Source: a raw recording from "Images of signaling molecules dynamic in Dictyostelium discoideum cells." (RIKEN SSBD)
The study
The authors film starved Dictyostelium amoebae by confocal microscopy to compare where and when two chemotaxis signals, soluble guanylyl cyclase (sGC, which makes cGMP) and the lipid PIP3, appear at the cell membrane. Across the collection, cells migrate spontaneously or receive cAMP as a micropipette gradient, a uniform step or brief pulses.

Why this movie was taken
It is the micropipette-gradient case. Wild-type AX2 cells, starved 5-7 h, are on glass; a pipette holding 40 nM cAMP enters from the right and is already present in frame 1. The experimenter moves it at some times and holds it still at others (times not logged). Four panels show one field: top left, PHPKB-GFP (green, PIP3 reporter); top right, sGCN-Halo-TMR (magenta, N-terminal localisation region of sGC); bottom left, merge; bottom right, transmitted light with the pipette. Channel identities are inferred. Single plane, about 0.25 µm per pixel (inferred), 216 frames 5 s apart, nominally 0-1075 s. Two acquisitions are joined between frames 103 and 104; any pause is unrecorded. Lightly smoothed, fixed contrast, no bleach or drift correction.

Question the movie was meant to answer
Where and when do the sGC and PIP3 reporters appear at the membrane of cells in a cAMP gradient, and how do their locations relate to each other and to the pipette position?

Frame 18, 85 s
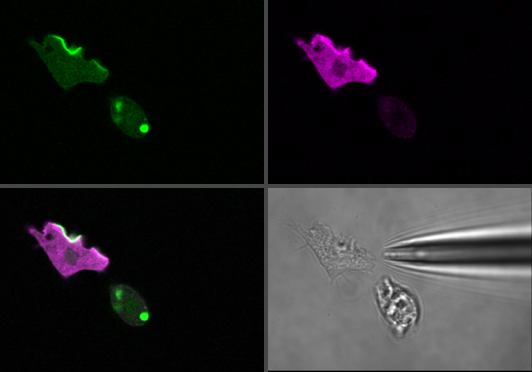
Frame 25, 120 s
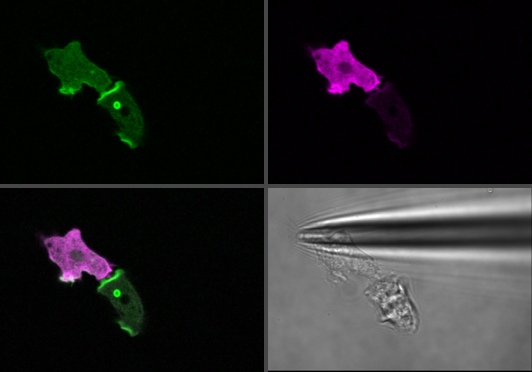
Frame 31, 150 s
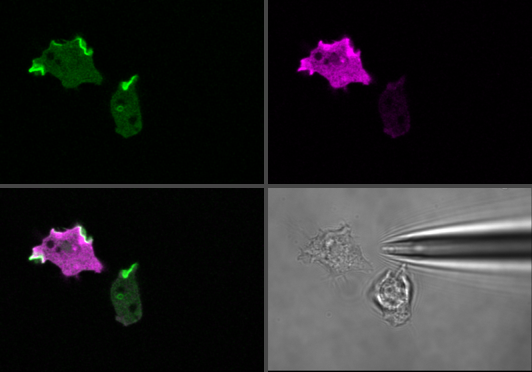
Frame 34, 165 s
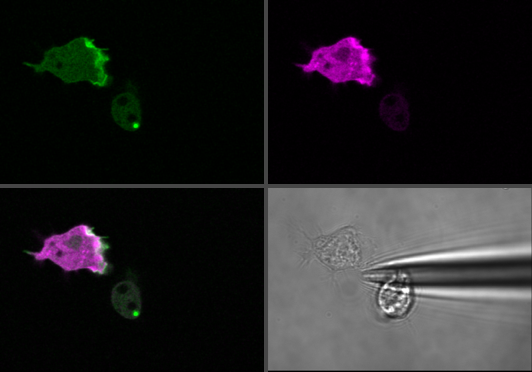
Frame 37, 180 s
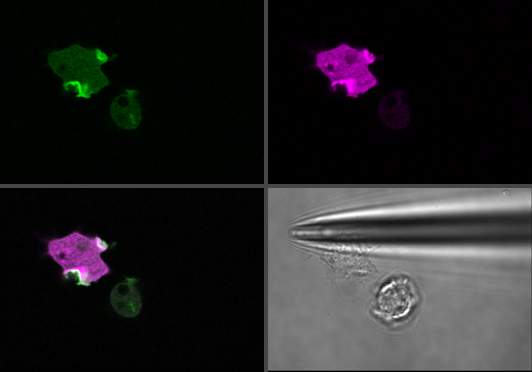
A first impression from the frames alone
The two reporters come apart in opposite orders: sGCN outlasts PIP3 at retiring fronts but leaves internalised PIP3 bodies first. Seen: the pipette-side cell keeps sGCN bright in lobes that have already lost PHPKB (about 85, 120, 160 and 220 s). In the second cell a PIP3 body is ringed by sGCN at 90 s and bare by 105 s with PIP3 undiminished. A second PIP3 body at the far end of that cell is equally intense at 90 s but has no sGCN ring. The cup closing at 730-735 s carries sGCN, and the resulting disc at 765 s does not. Inference: sGCN follows cortical actin or another cortical scaffold rather than the lipid, so sGCN loss could time cup closure and uncoating, and the ringed and bare bodies at 90 s would be younger and older. Known from other work cited in the notes: sGC localisation needs F-actin. sGCN reports docking, not cGMP production.

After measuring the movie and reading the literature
Enzyme reporter leaves engulfed vesicles before the lipid
In one of these amoebae, four of six followed vesicles clearly lost the reporter for a signalling enzyme before they lost the lipid reporter, possibly because the enzyme reporter sits on a short-lived actin coat; the claimed opposite order at withdrawing cell fronts is weak and appeared in only one of two cells.

Dictyostelium cells drink by folding their surface into cups. The lipid reporter PHPKB marks the cup membrane, and sGCN, the localising part of guanylyl cyclase, marks it too. The question is whether they part in opposite orders at vesicles and at withdrawing fronts. The cause cannot be tested here: this movie has no actin channel, no dextran to show sealing, and one plane.

At vesicles the order is real in the second cell, but less general than claimed. I followed six bodies, chosen because each could be traced from a ring or cup, and compared sGCN on the outline with random placements in cytosol. With one half-decay test for both reporters, sGCN goes first in four of six. The best case loses its ring by 100-105 s while the lipid halves at 125 s. The far-end body called bare at 90 s was ringed at 70-80 s, so it is simply older. The 735 s body is ambiguous, and the 225 s body is a tie. Saturated green without magenta excludes bleed-through. Saturation also means 'undiminished' cannot be claimed, and it may delay the apparent loss of lipid.

Unselected tracks speak for caution. In that cell one of 15 automatic tracks passed the criterion and seven were bare throughout; several were fragments. The pipette-side cell gave 0 of 14, with two contrary tracks, one gaining sGCN while the lipid stayed. Fig1A bodies were bare in 19 of 19, which fits early shedding but equally bodies that never had sGCN.

At withdrawing fronts the claim is weak. Compared with rim points of equal GFP and no recent lipid, the pipette-side cell keeps 0.06-0.13 cytosol units of extra sGCN for up to 30 s; the second cell keeps none and is slightly lower at 15 s. Lag correlations agree in direction, strongly in the first cell only. 'Opposite orders' therefore rests on two different cells.

Actin is the simplest account, and it is inference. sGC needs F-actin to reach the membrane (review PMC10933043), and sGC and LimE rings overlap in Fig2C. New macropinosomes keep an actin coat briefly, and failed cups lose PIP3 before F-actin (PMC7614961; PMC7616836). That sGCN loss times closure is not supported. Late green may include PI(3,4)P2.

Light smoothing, gamma, clipping and a single plane could shift half-times or make a body leave the section; they do not easily give a closed ring that vanishes around a body still in focus, as in the best case.

What is left as new is narrow: a cyclase localisation region on cups, shed before the lipid reporter in four of six bodies of one cell. The source paper could not be read, and searches found no earlier report.

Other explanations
1. Geometry: an open cup or cortex in section gives the ring, and the bare body is the same membrane away from the cortex. Possible for B, C, D and H, which lie near the edge; less so for A, ringed and bare at similar depth (about 10 px). About 20%.
2. Sensitivity: the sGCN ring is faint (1.3-2.5 x cytosol, noisy cell) and the PHPKB body is bright and saturated, so sGCN reaches its null first even if both decay together. The half-decay test reduces this for A, B, H and D, not for C and E, and saturation delays the apparent PHPKB half-time. About 20%.
3. Late green is partly PI(3,4)P2, which rises after closure (PMC7614961, PMC7616836). PHPKB specificity was not established here. About 30%, not exclusive.
4. Bleed-through or bleaching: excluded for the rings.
5. Fronts: thickness, z or registration. PHPKB is only a rough volume marker. About 45%.
6. sGCN lost for a reason other than actin: not excluded, about 15%.

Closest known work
Nearest: PMC7614961 (passages read). Same: released macropinosomes keep an F-actin coat and PIP3, then lose both; failed cups lose PIP3 first, then F-actin. Differs: F-actin reporter, not sGCN. Left as new: the guanylyl cyclase localisation region is on macropinocytic cups and is shed from the body before PHPKB, in 4 of 6 bodies of one cell.
PMC7616836 (passages read): coat and PIP3 reporter kept 'some seconds'; membrane detaches from scaffold; PI(3,4)P2 rises after closure.
PMC10806400 (passages read): actin rapidly dismantled after closure, PIP3 to PI(3,4)P2; IqgC leaves as that conversion proceeds. Same kind of result for another protein.
PMC10933043 (passages read): sGC depends on F-actin, independent of PIP3.
PMC5813501 (passage read): PIP3 lost after closure.
PMC545927: tried, not in the open collection.
Searches for guanylyl cyclase on macropinosomes or cups returned none.

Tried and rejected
- First rim analysis: edge-diluted; replaced by brightest-third rim values with GFP-matched controls.
- First automatic body table: includes open cups and cortex, and its printout was cut at frame 109 by the output limit, not by a failure of detection. Replaced by hand-seeded tracks and automatic tracks.
- 'Six of six bodies lose sGCN first' (my first reading): narrowed to 4 of 6 after applying one half-decay test to both reporters.
- Body H rises above null again at 650 s (z 2.6), beside a new cortical PIP3 patch; and is at null at 610 s while still an open cup (z 0.9).
- GFP bleed-through as cause of rings: rejected.
- Far-end body never had sGCN: rejected, ringed at 70-80 s.
- Fig3C automatic values: discarded (mis-merged cells).

